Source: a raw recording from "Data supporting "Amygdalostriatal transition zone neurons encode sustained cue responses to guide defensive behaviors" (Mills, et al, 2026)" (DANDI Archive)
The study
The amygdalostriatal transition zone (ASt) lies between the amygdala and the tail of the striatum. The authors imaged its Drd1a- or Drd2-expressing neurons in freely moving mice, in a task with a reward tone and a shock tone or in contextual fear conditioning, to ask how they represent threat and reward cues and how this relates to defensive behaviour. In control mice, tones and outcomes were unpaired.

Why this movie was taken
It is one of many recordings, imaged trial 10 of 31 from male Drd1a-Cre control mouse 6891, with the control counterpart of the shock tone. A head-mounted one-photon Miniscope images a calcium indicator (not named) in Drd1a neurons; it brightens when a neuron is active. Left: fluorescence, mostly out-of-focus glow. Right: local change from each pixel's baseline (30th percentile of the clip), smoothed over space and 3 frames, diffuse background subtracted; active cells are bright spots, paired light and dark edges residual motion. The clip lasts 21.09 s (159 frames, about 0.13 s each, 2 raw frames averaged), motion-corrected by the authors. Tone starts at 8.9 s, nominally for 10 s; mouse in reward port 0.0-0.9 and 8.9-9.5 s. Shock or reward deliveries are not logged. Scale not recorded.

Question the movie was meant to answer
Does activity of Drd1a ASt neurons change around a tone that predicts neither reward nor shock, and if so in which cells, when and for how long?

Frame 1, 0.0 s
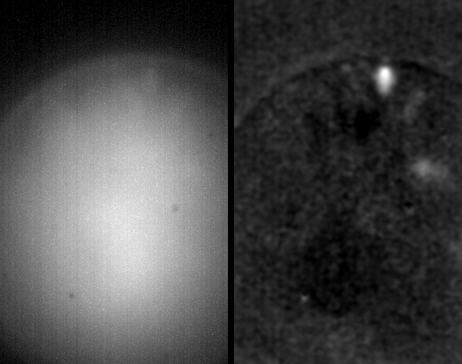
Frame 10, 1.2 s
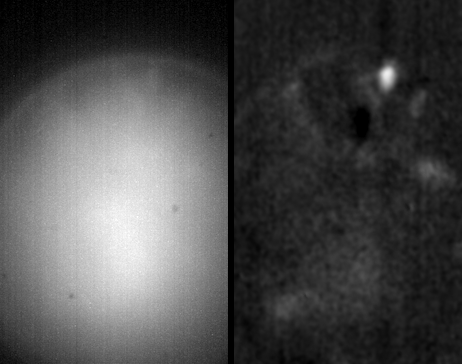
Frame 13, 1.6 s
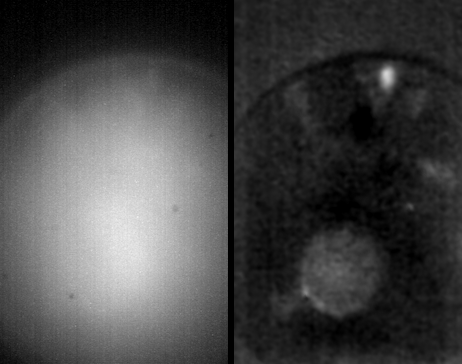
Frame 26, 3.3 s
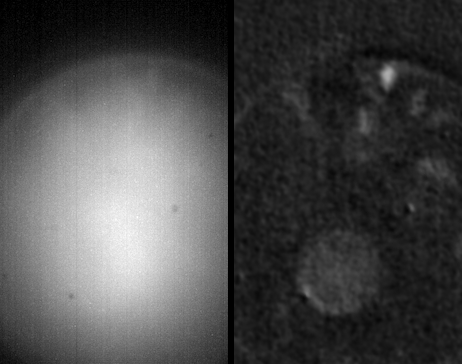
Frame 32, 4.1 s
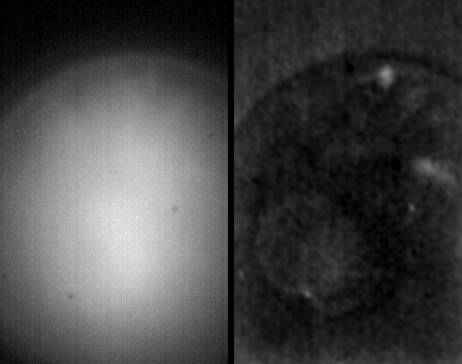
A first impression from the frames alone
Activity passes along a row of neighbouring Drd1a sources in one spatial direction, and the starting end goes below baseline. Seen: the four sharpest sources dominate in the order they lie along the rim. The first neuron is brightest from 0 s, its neighbour is strongest near 8.5 s, the next near 11.5 s and the last near 17.8 s. The side active early (deeper source, and later the first neuron's site) is dark by 17-20 s. The oval source's site looks dark early and at 8.4-9.9 s. Inference: this could be a slow local hand-over of activity shaped by shared input, neuromodulation or collateral inhibition. Two cautions apply. Four items fall into a monotonic order by chance fairly often (2 of 24 orders), and slow tissue tilt or focus drift could bring one side in as the other leaves. The fast onsets argue against drift as the only cause. The notes recorded the order in time but not its single direction or the matching losses.

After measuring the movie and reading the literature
Cell firing order along a row: likely chance
Four bright spots in one recording of a mouse brain do peak one after another from right to left, but at least two other active spots break that order, no comparable order was found in five other mice, and most of the apparent dimming comes from how the picture was computed.

The deciding test, the same cells over this mouse's other 30 trials, could not be run. What follows is one trial.

The first reader saw activity pass along a row of Drd1a sources while the starting end went dark. The order of the four named sources is real: in raw fluorescence against local surroundings they peak at 0, 8.5, 11.6 and 17.9 s, far above noise. Averaging two raw frames and smoothing over three cannot create gaps of seconds. The excerpt does matter: the first cell is brightest at the first frame, so its onset is unseen. Drift, tilt, focus and brightness terms fit 32-62% of these traces' variance, which counts against dismissing motion, but the order survives their removal.

The order is weak evidence for propagation. Two of the eight measured sources, both far left, peak near 7 s, before the oval; a third near the rim peaks at 20.7 s but may be contaminated by the lens edge. The second cell first fires at about 2.5 s, long before the tone. With direction chosen afterwards, half of all permutations of four such positions are perfectly ordered; with other sources p is 0.13-0.44. Some results go the other way. The first reader's five sources alone relate distance to time difference (p 0.047), but that set was picked for its order and the relation vanishes with the left-hand sources added (p 0.71 and 0.62). An uncleaned list of 34 spots gives low p values with the opposite left-right trend.

The losses below baseline are mostly processing. The panel subtracts each pixel's 30th percentile, so a source that decays throughout ends below zero; in raw contrast the first cell reaches a flat floor. The last cell's dip at the oval's peak disappears in raw contrast and matches the subtraction halo. The oval has no raw dip at 8.4-9.9 s, although the predicted halo is smaller than its panel dip. The first cell decays faster after three of four neighbour onsets, but no more than at random times. Inhibition too small to see through slow decay is untested.

None of five movies from other mice has a significant axis (p 0.075-0.87), and rows of four are monotonic in 0-5% of cases against 8.3% expected. One has a nominal distance effect, p 0.044 uncorrected; two are weak nulls.

The passages read in the source paper mention no spatial order. The nearest opened paper reports moment-by-moment recruitment of striatal neurons with distance-independent correlations. My reading, inferred, is ordinary sparse activity ordered by chance; nothing new is established.

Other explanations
1. Local hand-over by shared input or neuromodulation, about 6%. For: order of A-D, Mantel p 0.047 in A-E. Against: G and H (and perhaps F) out of order, B's early bursts, null with all sources, no repeated axis. Mechanism untested.
2. Collateral inhibition, about 3%. For: A decays faster after 3 of 4 neighbour onsets. Against: same as random times; B and C show none. Slow indicator decay would hide small effects, so not excluded.
3. Tissue tilt, focus or drift making the order, about 6%. For: those terms fit 32-62% of A-D variance, and the tissue moves about 1 px. Against: order survives regression; onsets of C and D are about 1 s and confined to the cell; marker changes small. A contribution to the slow falls of A and E remains possible.
4. Cells tied individually to movement or port entry, about 5% as a cause of the order. Speed rises from about 9 s; not tested, one trial. Compatible with the main explanation.
5. For the dark sites only: percentile baseline and halo, about 85%. Shown for A and D; inferred for E; partial for C, where predicted halo is smaller than the dip.

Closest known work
PMC11057506 (opened by keyword), nearest: striatal microendoscopy in freely moving mice, sparse GCaMP6f. Distinct subsets engaged moment by moment, low reliability, distance-independent pair correlations. Same: sparse changing recruitment without spatial organisation. Differs: not Drd1a ASt cells, many sessions. It cites Barbera 2016, Parker 2018 and Shin 2020 as reporting co-active clusters (not opened). 
PMC10611775 (opened by keyword): striatal acetylcholine waves with instantaneous velocities within about +/-10 mm/s. Same: spatially ordered signal. Differs: transmitter release, much faster than steps of seconds here. 
PMC11482940 (abstract only): striatal lateral inhibition; mechanism only.
Left as new: nothing that this one trial establishes.

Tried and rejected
The automatic spot list of the main movie has low p values but mixes in specks, rim and glow; reported as contrary, not used as support. 
My first statement that F firmly breaks the order is withdrawn: its rim site is partly contaminated. 
My first gradient range (+/-0.7%) came from sampled frames; the full range is -1.1 to +1.3%. 
Mantel test in the five other movies: rho -0.05, 0.09, -0.09, 0.19, 0.01; p 0.81, 0.19, 0.92, 0.044, 0.43. 
A wave inside C: its two lobes half-rise together at 10.95 s; their decays differ somewhat (0.36 against 0.26 of peak at 20 s). 
other4 is nearly signal-free and other6 dominated by a synchronous event at 18-19 s, so both are weak nulls.

